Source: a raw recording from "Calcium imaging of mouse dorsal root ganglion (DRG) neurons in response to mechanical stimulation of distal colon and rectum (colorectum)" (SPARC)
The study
The authors record from ganglia (T12 to S1) kept ex vivo and still connected to the distal colon and rectum, to characterise how colorectal sensory neurons respond to chemical stimuli and where they lie. Mechanical stimuli (distension, fluid flow along the lining) were given first. The deposit holds many such recordings; nobody chose this one for what it shows.

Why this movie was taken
It is one recording of the S1 ganglion of a female mouse, 16 weeks, zymosan group. The stimulus, read from the file name, is probably graded distension (15 to 60 mmHg); onset times are not recorded. VGLUT2 sensory neurons express GCaMP6f (brighter when calcium rises); widefield. Top panel: fluorescence as deposited, reduced in size. Bottom panel: same field, aligned, each spot's rise over baseline relative to its surroundings (black none, white 4%), lightly smoothed; it hides field-wide changes, and movement, focus shifts, debris or dust can light it up. 175 frames, one in 12 of 2100 kept, about 35 s (timing inferred from this mouse's other recordings), so brief events can be missed. Scale unknown. Few of a ganglion's neurons serve the colon.

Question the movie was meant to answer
Do any neurons in this ganglion change their calcium signal during the recording, and if so which and when?

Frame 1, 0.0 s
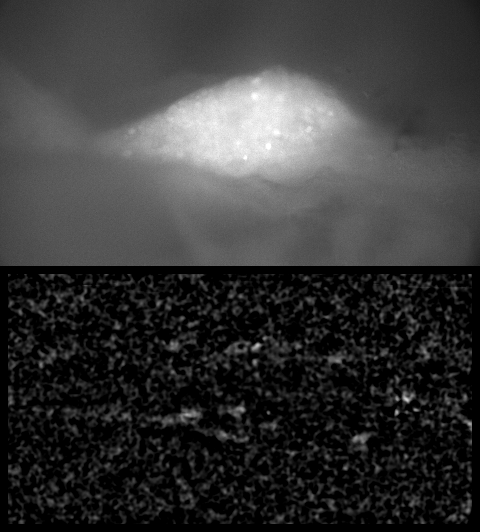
This S1 dorsal root ganglion holds the cell bodies of sensory neurons, tapering at both ends where it probably continues into nerve or root. Each neuron sends one axon branch to the periphery and another toward the spinal cord, and from sacral ganglia a minority reach the distal colon and rectum, mainly through the pelvic nerve. When the gut wall stretches, mechanically gated channels depolarise those endings. Spikes that travel back and invade the cell body open voltage-gated calcium channels, and calcium binding brightens GCaMP6f in the VGLUT2 neurons. Graded distension, probably the stimulus here, would recruit low-threshold afferents first and others only at higher pressures. In other work, colorectal zymosan sensitises these afferents, but one recording cannot test that.

At the start most neurons appear to be at rest. The packed cell bodies share a diffuse glow, partly out-of-focus light from deeper cells, and a few round somata stand out. Their brightness could mean more indicator, higher resting calcium or a shallower position, so it is not evidence of firing. The relative-rise map shows only weak patches, several along the ganglion's margins or outside it, which fits slight tissue movement better than neurons responding. No neuron can yet be called active.

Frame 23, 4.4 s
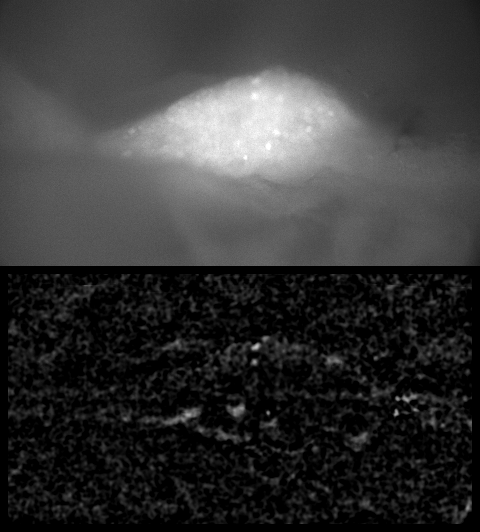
One neuron gives small calcium transients in these 4.4 s. A dim soma beside the brightest deeper soma, on its lower-margin side, brightens by about 2% over its surroundings at about 2.5 s and again at about 4.1 s, each time within 0.2 to 0.4 s and fading over roughly a second. That is the shape of GCaMP6f after one or a few spikes, and the ganglion is still at both moments, so spontaneous firing is likelier than movement. The other somata keep nearly the same brightness.

Two small spots near the upper margin and one deeper in the ganglion lie over bright somata and stay in place without a distinct rise or decay. These cells may sit slightly above their baseline calcium, but a small shift of a bright cell would look the same. Movement or focus is favoured by the faint arc that comes up along the upper margin by 0.8 s and the cluster beyond the ganglion's tapered end. If distension has begun, it has not visibly recruited any afferent; it may simply not have started.

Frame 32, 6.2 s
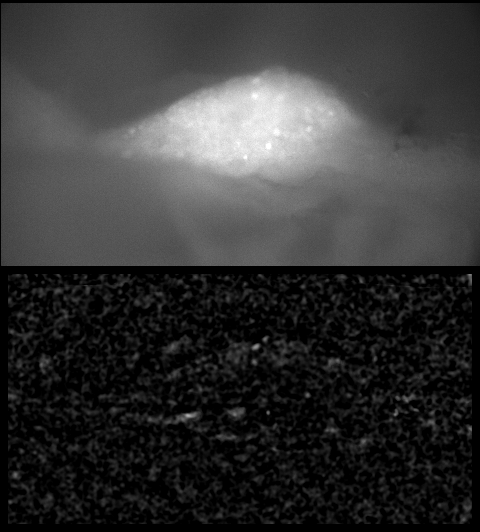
No neuron shows a clear new transient; instead the whole ganglion makes an abrupt step at about 5.6 s. An empty strip opens at the image border within about 0.2 s and then stays constant to 6.2 s, so the tissue has been carried about half a bright soma's width and is being held there. The patches in the relative-rise map weaken with the step: those along the ganglion's margins, those over the two bright somata near the upper edge, and the cluster beyond the tapered end. Separate neurons would rarely lose calcium in step with structures outside the ganglion. This strengthens the movement reading of the spots over those two somata.

One faint spot does emerge as the step begins, over a bright soma away from the upper margin, and persists to 6.2 s. It is weak and coincides with the shift, so it is not convincing evidence of a calcium rise. Because the ganglion remains connected to the colon, distension could be tugging on it; a sudden step followed by a hold would suit that better than a slow gut contraction, but this is a guess.

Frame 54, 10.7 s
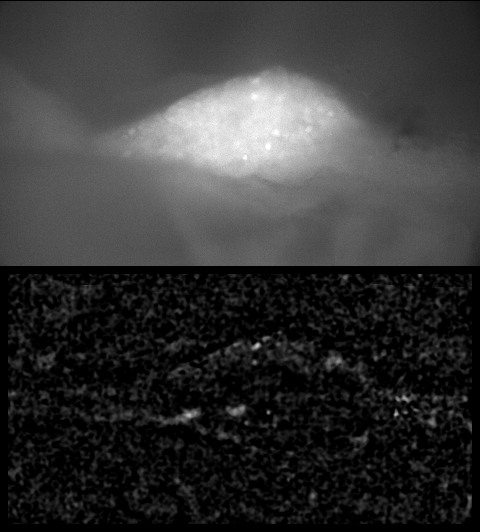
The dim soma beside the brightest deeper soma fires again, while the ganglion is held displaced. It brightens at about 8.0 s within one sampled interval and fades over about a second, some 2.4 s after the step and with no movement at that moment. Two similar transients came before the step, so ongoing spontaneous firing explains it better than distension.

The ganglion holds its new position for about 4.7 s, until 10.1 s, then jumps most of the way back by 10.3 s as the empty border strip narrows. The relative-rise patches strengthen together by 10.7 s: an arc along the upper margin, the opposite shoulder, the two spots over the bright upper somata, and the cluster beyond the tapered end. Tissue outside the ganglion brightens with them, so the return explains this better than simultaneous firing; the same patches weakened together with the step out. The faint spot that appeared over another soma at 5.6 s is lost by 7.0 s, flickers weakly at 7.6 s and is absent at 10.7 s, so it was probably noise or movement. No neuron responds in time with the step or the return.

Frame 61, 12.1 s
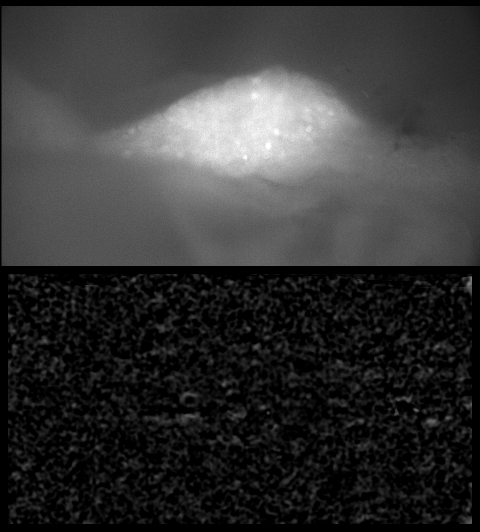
The ganglion makes a second abrupt step at 12.1 s, larger than the first. The empty border strip widens within about 0.2 s to nearly one bright soma's width, and the relative-rise patches, nearly steady until 11.7 s, are almost gone by 12.1 s: the upper-margin arc, the two spots over bright upper somata, the opposite shoulder and most of the cluster outside the ganglion. Calcium clearance from separate cell bodies would rarely finish in step with non-neuronal structures. The somata become very slightly softer while the specks beyond the tapered end sharpen, so the tissue has moved a little away from focus as well as sideways.

The active soma beside the brightest deeper soma brightens weakly at about 11.1 s, but a slight jitter of the tissue follows at once, so this one is doubtful. The tiny spot over the brightest deeper soma nearly disappears with the step, so it was probably movement. A faint ring emerges inside the ganglion at 12.1 s where no bright soma lies; a mark fixed in the optics could produce it. The second step follows the first by about 6.5 s, which hints at a repeated pull, perhaps distension.

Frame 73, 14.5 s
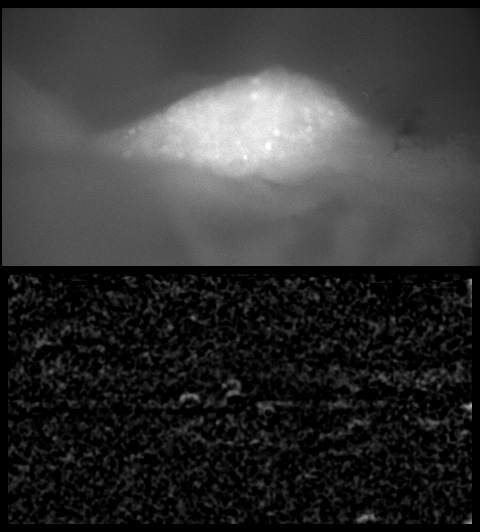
The active soma beside the brightest deeper soma brightens again at about 12.3 to 12.7 s and fades by about 13 s. The rise follows the step by only 0.2 to 0.6 s, so a response to the pull is possible, but the spot is compact and soma-sized, outlives the jump while the tissue is held still, and the same cell fired before any step. Ongoing spontaneous firing remains the simpler reading.

The ganglion otherwise settles into its displaced position. In the relative-rise map, two small crescents inside the ganglion become clear by 12.5 s, then hold nearly the same shape and strength to 14.5 s. A spiking cell body should brighten across its round outline and then fade, whereas these are bright along one edge and dark beneath, with no matching bright soma in the fluorescence. Specks or shading fixed in the optics would look like this once the moving tissue is realigned; the empty strip at the image border and a straight dark line near the crescents support that reading. The bright somata dim slightly at most, and no other afferent has visibly been recruited; weak or brief responses could be missed.

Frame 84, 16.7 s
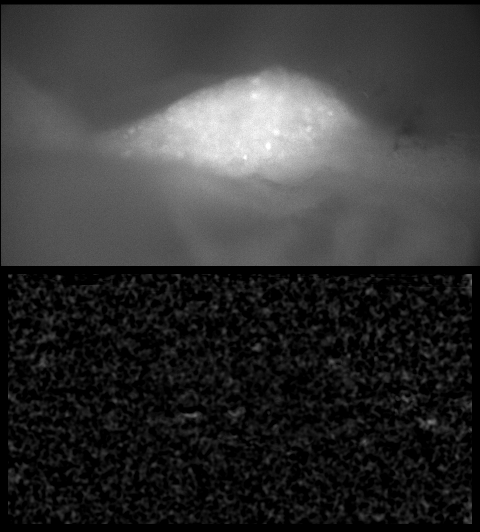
No neuron shows a clear transient in this interval, and the ganglion has probably slipped partway back toward its earlier position. The two crescents inside it hold their shape and strength until 16.3 s, then vanish together by 16.7 s, along with the straight dark line beside them and patches at the image border. Two neurons could not plausibly clear calcium in step with structures that are not cells. Fainter, flatter streaks appear just below where the crescents lay, as expected if fixed optical marks now fall on a different part of the realigned tissue. The narrower empty strip at the image border fits this return, so the earlier reading of the crescents is strengthened.

The soma beside the brightest deeper soma, which fired at 12.3 to 12.7 s, stays near its baseline here, though the ganglion is held displaced almost throughout. The ganglion held this position for about 4.5 s before jumping, much as long as the first hold. Tugging by the attached gut could do that, though so could handling, and no afferent has visibly responded to it.

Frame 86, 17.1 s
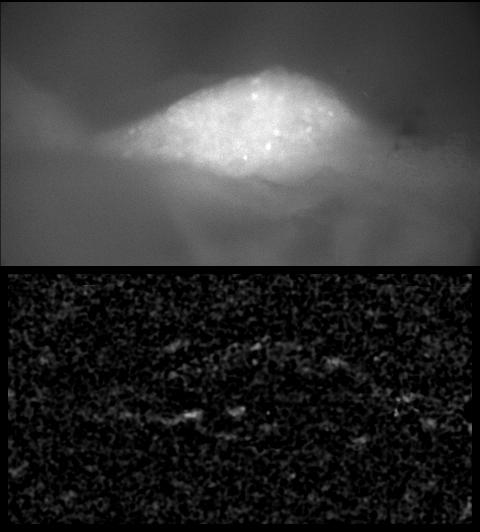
No neuron shows a calcium transient here; the ganglion has probably moved again, further back toward its earlier position. By 16.9 s the relative-rise patches return together, and they strengthen slightly by 17.1 s: the upper-margin arc, the opposite shoulder, the spots near the bright upper somata and the cluster outside the ganglion. This is nearly the set that faded in step at 12.1 s, and the empty strip at the image border has narrowed again, so a reversible displacement explains both changes better than neurons firing.

The tiny spot over the brightest deeper soma also reappears with the rest, as a sharp-edged cell shifting slightly would produce, while the soma itself does not visibly brighten. The two streaks near the lower margin intensify and stay flat or crescent-shaped instead of filling a round cell body. They lie close to the dark areas that sat beneath the crescents, so they probably mark tissue that the optical shadows cover whenever the ganglion is displaced and uncover when it returns. Such marks would stay with the realigned tissue, and their timing also argues against two responding neurons.

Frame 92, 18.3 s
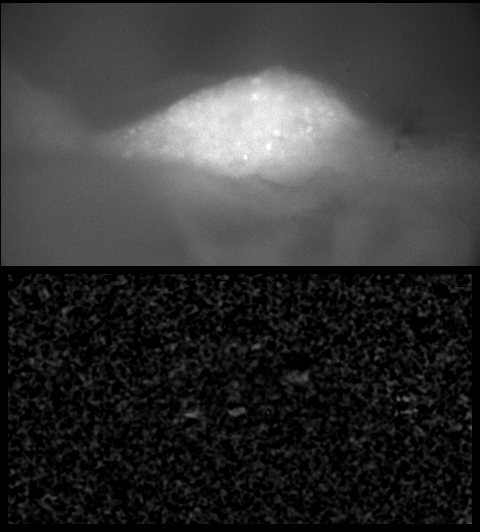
No neuron shows a calcium transient here, and the ganglion has probably begun to move once more. The relative-rise patches hold nearly steady from 17.1 to 18.1 s, then most weaken or vanish together by 18.3 s, including those on the upper margin, the opposite shoulder and the cluster outside the ganglion. The empty strip at the image border widens slightly at the same moment, as it did more strongly at 12.1 s, so the tissue is again leaving its earlier position.

Over the brightest deeper soma, the tiny spot becomes a faint ring with a dark centre. Rising calcium should brighten the middle of a cell body too, so a slight change in focus or alignment is more likely. One faint new patch appears inside the ganglion near a group of bright somata, but it arrives with the movement and has a dark area beside it, like the earlier crescents. It would need to persist and then decay independently of movement to suggest an afferent responding.

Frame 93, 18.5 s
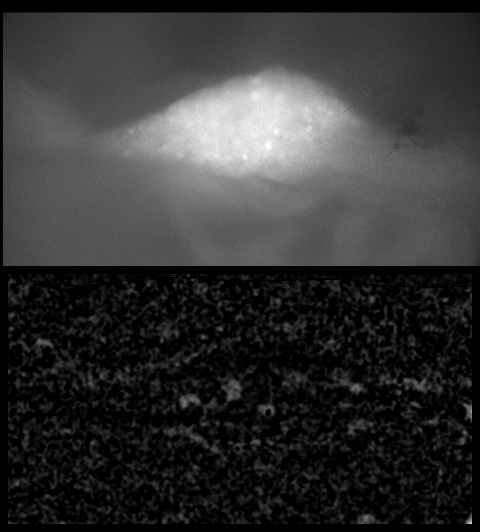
No neuron shows a calcium transient here; the whole ganglion has probably made a larger jump and moved slightly out of focus within about 0.2 s. The empty strip at the image border widens to nearly two bright soma widths, several bright somata soften, and specks beyond the tapered end become crisper, so the focal plane has probably moved relative to the cells. This third step comes about 6.4 s after the second and carries the tissue further.

The brightest deeper soma shows the blur best: its relative-rise ring becomes a stronger halo around a black centre, and a smaller bright soma nearby gains a faint ring. Defocus spreads a cell's light outward and dims its middle, whereas rising calcium should brighten the middle too. The two crescents also return, with dark areas where the flat streaks lay, as fixed optical marks would produce once the tissue is displaced again. The patch near the group of bright somata has largely faded with this jump, so it does not behave like an afferent response.

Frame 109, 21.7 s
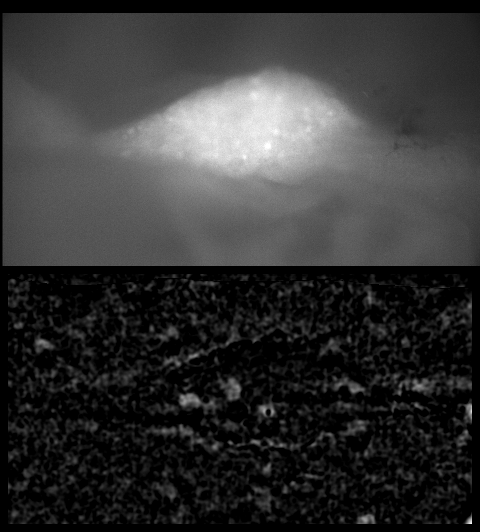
The active soma beside the brightest deeper soma fires again while the ganglion is held displaced. It brightens by about 2% at 20.3 to 20.5 s and fades over roughly a second, with no change in the tissue's position. The rise comes about 1.8 s after the jump, so it is not clearly tied to it, and it separates from the steady patterns around it by having both an onset and a decay.

The ganglion itself has settled slightly out of focus. By 19.1 s faint rims have strengthened along parts of both the upper and lower margins in the relative-rise map, and they persist with only small fluctuations to 21.7 s. A pure sideways shift should brighten one margin and darken the opposite one, so rims on both sides fit defocus spreading the ganglion's glow outward. The brightest deeper soma keeps its halo around a black centre, again the pattern of blur. The two crescents also hold, and a similar patch outside the ganglion, clearest at 19.1 s, has the same dark area beneath it. Finding this form where no cell bodies are visible strengthens the optical-mark explanation.

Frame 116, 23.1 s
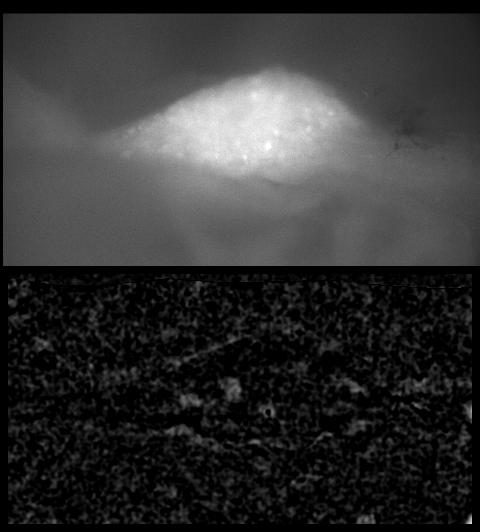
No neuron shows a calcium transient here; the ganglion stays held in its displaced, slightly defocused position throughout. The empty border strip keeps the same width to 23.1 s and the somata stay equally soft, so this third hold has now lasted about 4.6 s. Through 22.9 s the margin rims, both crescents and the halo around the brightest deeper soma persist with only small fluctuations, which neither a burst nor a fading afferent response would do.

By 23.1 s these features all weaken in the relative-rise map, together with the similar patch outside the ganglion, although the fluorescence shows no matching shift or refocusing. The map is smoothed slightly over time, so this dimming probably belongs to a movement on the point of happening and not to calcium clearing from cells. The bright somata keep nearly the same brightness through the hold, and the soma that fired at 20.3 to 20.5 s has returned to its baseline. No afferent has visibly been recruited by the pull.

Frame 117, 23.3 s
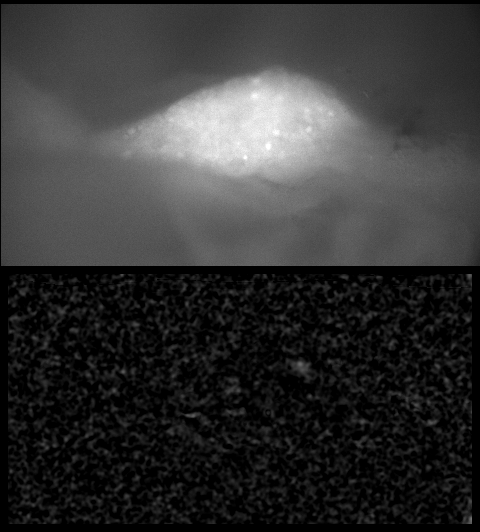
No neuron shows a calcium transient here; the ganglion has probably jumped most of the way back toward its earlier position and focus within about 0.2 s. The bright somata sharpen together while the specks beyond the tapered end blur, the reverse of the 18.5 s jump, and the empty strip at the image border narrows. In step with this, the margin rims and both crescents largely vanish from the relative-rise map. The halo around the brightest deeper soma shrinks to a trace, which supports reading it as defocus. Flat streaks return just below where the crescents lay, again as expected of fixed optical marks.

One diffuse patch appears beside the group of bright somata, apparently where one appeared briefly at 18.3 s. It is broader than a single bright soma, has a dark area beneath it and again arrives with a jump, so an optical mark is likelier than a recruited afferent. Only a rise and decay while the tissue stays still would suggest otherwise.

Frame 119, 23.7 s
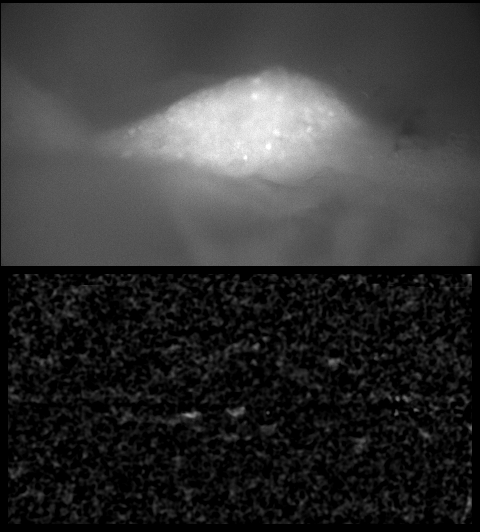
No neuron shows a calcium transient here; the ganglion has probably moved a little further back toward its earlier position. By 23.5 s the relative-rise map regains much of the pattern seen at 17.1 s, though more weakly: spots near the upper margin, the opposite shoulder, the cluster outside the ganglion and the tiny spot over the brightest deeper soma. These hold to 23.7 s, while the empty strip at the image border narrows slightly. The recurrence of one pattern, including parts outside the ganglion, fits a return to nearly the same position better than the same cells firing again.

The diffuse patch beside the group of bright somata is already faint by 23.5 s and essentially gone by 23.7 s. That is fast for calcium clearing from a cell body and coincides with the shift, so it was probably not a recruited afferent. The two flat streaks strengthen without filling round cell bodies, and the bright somata themselves do not visibly brighten.

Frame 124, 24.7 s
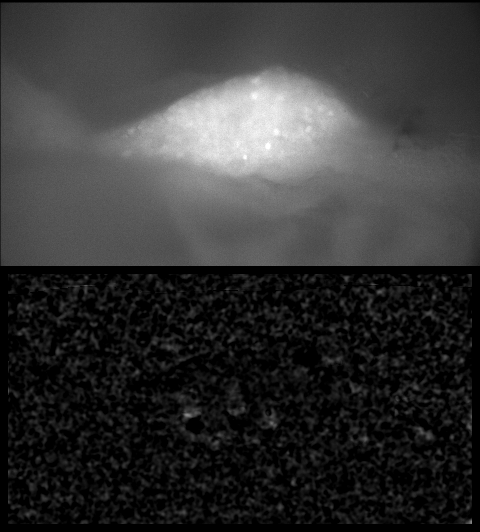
The active soma beside the brightest deeper soma fires again while the ganglion rests near its earlier position. It brightens from about 24.3 s to a peak near 24.7 s, about 2% over its surroundings, with the empty border strip unchanged and the somata equally sharp. In the relative-rise map this is the weak patch beside the brightest deeper soma, which appears before anything else changes. A transient between two pulls shows that this neuron does not need the displacement to fire.

The ganglion holds a steady position through 24.7 s in the fluorescence. The spots near the upper margin, the opposite shoulder and the cluster outside the ganglion persist in the map through 24.5 s, and the two streaks tilt slightly at 24.3 s without filling round cell bodies. By 24.7 s most of this pattern fades together and a faint dark-centred ring replaces the tiny spot over the brightest deeper soma. No shift or blur accompanies this, and the map is smoothed over time, so the fading probably anticipates a jump that has not yet happened. The bright somata keep nearly the same brightness.

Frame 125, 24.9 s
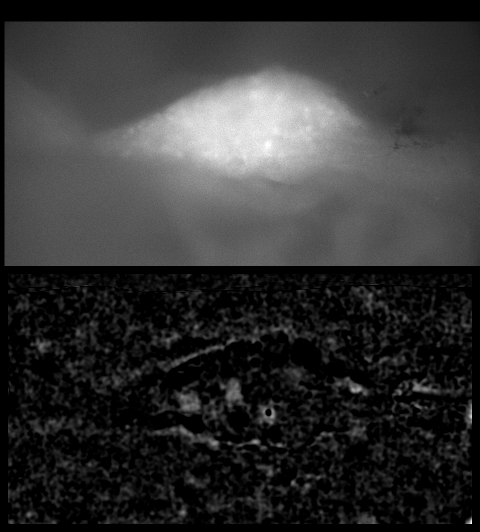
No new calcium transient can be told apart here. The whole ganglion has probably made its largest jump so far, to about three bright soma widths, and gone further out of focus, within about 0.2 s. Most bright somata blur into the shared glow, while the specks beyond the tapered end become crisp and the empty strip at the image border widens to its greatest extent. Rims return along both margins, and the brightest deeper soma regains a strong halo around a black centre, as blur would produce while its middle dims.

Two broad patches now fill the region where the crescents lay, each with a dark area below. Their size could suggest responding cells, but no bright somata match them. A fixed shadow in the optics would explain the pair, brightening tissue it uncovers and darkening tissue it now covers, with broader patches after a larger displacement. Distension could be pulling on the ganglion, each pull stronger than the last, but that remains a guess, and this much blur could hide a weak afferent response.

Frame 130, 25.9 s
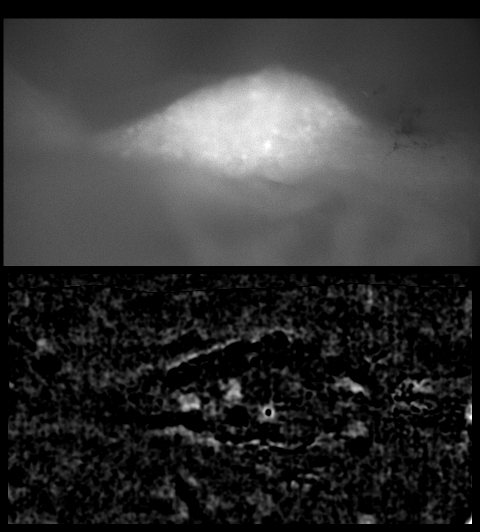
No neuron shows a calcium transient here; the ganglion probably recoiled slightly from its largest displacement by 25.1 s, then held still, a little out of focus, to 25.9 s. The empty strip at the image border narrows, a few bright somata become slightly more distinct, and the dark area under the upper margin shrinks, as partial recovery would produce.

The two broad patches inside the ganglion strengthen slightly with that recoil, then stay level for about 0.8 s. Tonic firing could hold such a plateau, but their onset with the jump, and the lack of matching bright somata, still favour a fixed optical shadow. The brightest deeper soma keeps its halo and black centre. A diffuse patch toward the tapered end, near the lower margin, also becomes clearer by 25.1 s and persists; it is broader than a single soma and probably reflects the new position too. If distension is holding the tissue here, no visible afferent responds independently of the movement.

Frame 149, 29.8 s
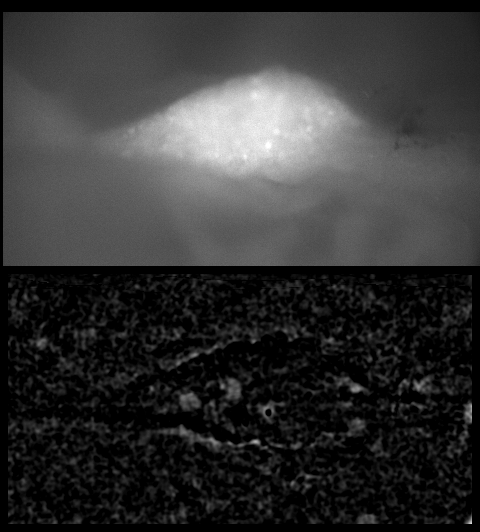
The active soma beside the brightest deeper soma fires once more during the hold. It brightens by about 2% at 27.3 to 27.6 s and fades over roughly a second, while the ganglion stays still. The rise comes about 2.4 s into the hold, and as this cell has also fired with the tissue at rest, nothing ties it to the pull.

The ganglion held its displaced, slightly defocused position until about 29.6 s, a fourth hold of nearly 5 s, then moved partway back by 29.8 s. Through 29.2 s, both broad patches, the margin rims and the halo around the brightest deeper soma stay nearly level. A burst-driven calcium signal would normally decay over those three seconds, and tonic firing would not explain why structures outside the ganglion hold equally steady. By 29.8 s these features have all dimmed together, while the bright somata look sharper and the empty strip at the image border is narrower. The two patches now look rounder, more like cell bodies, but no bright somata match them and they weaken with everything else. No other afferent visibly responded during the hold.

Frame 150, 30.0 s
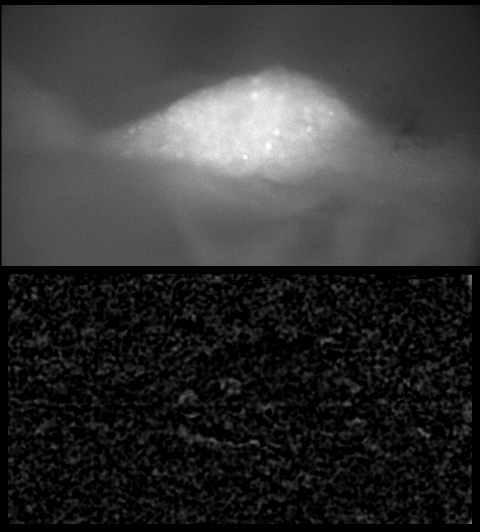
No neuron shows a calcium transient here; the ganglion has probably moved most of the way back toward its earlier position and focus within about 0.2 s. The bright somata sharpen together, including small ones toward both ends of the ganglion, and the empty strip at the image border narrows. As the blur clears, the upper-margin rim nearly disappears from the relative-rise map, the lower one fades to a trace, and the brightest deeper soma keeps only a weak remnant of its halo.

The two broad patches lose their filled, rounded form and shrink to faint arcs, so their brief likeness to cell bodies at 29.8 s was probably coincidental. A thin flat streak appears just below one of them, so traces of both the displaced and returned patterns are present, as a fixed optical mark would produce at an intermediate position. Calcium leaving a neuron should dim its round outline gradually, without changing its shape. No afferent has visibly been recruited.

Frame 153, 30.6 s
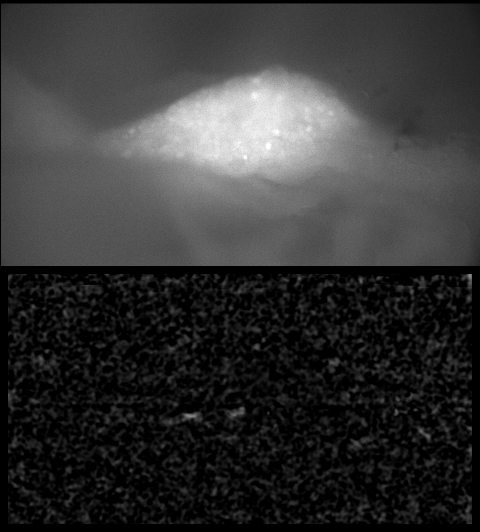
No neuron shows a calcium transient here; the ganglion has probably finished most of its return and is settling close to its earlier position and focus. By 30.2 s the rim along the lower margin has nearly gone and the faint arcs left by the two broad patches are fading. The brightest deeper soma has also lost its halo, while the soma itself stays sharp and about equally bright.

The two flat streaks below those arcs strengthen stepwise to 30.6 s. A rise over half a second could suit GCaMP6f in a spiking neuron, but the streaks do not fill round cell bodies, and they also grew after the returns at 16.7 and 23.3 s, so settling tissue over a fixed optical mark remains likelier. A faint spot on the opposite shoulder and a tiny one near the upper somata also reappear, as on earlier returns. The repeated pattern follows position, with no afferent visibly recruited.

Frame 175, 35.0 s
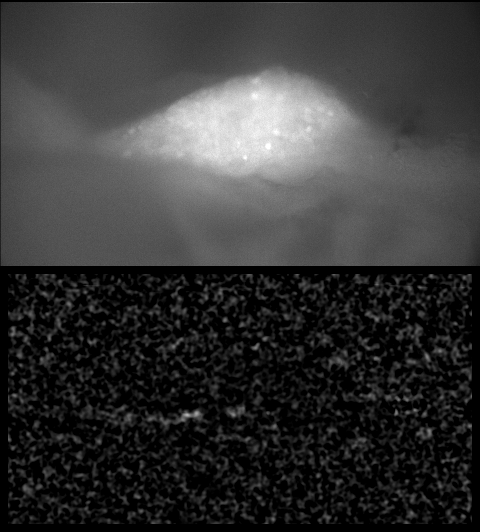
The ganglion stays near its earlier position with no further step, and no neuron clearly fires. The active soma beside the brightest deeper soma is quiet until a weak rise at about 34.2 to 34.4 s, too small to be sure of. The other bright somata keep nearly the same brightness, while the cluster outside the tapered end and faint spots near the shoulder return gradually, as on earlier returns. The two flat streaks hold for more than four seconds without filling round cell bodies or decaying, unlike a burst response.

The last frame shows coarser grain in the relative-rise map, but the fluorescence is no noisier, dimmer or softer than just before, so this is an effect of how the map ends and says nothing about calcium.

Over the whole recording, one soma convincingly changed its calcium: brief transients at about 2.5, 4.1, 8.0, 12.5, 20.5, 24.6 and 27.4 s, some before the first pull, some during the holds and one between them. That pattern suggests spontaneous firing. No neuron brightened with each displacement. Few S1 neurons serve the colon, and brief, deep or blurred responses could be missed, so this does not show that colorectal afferents stayed silent.

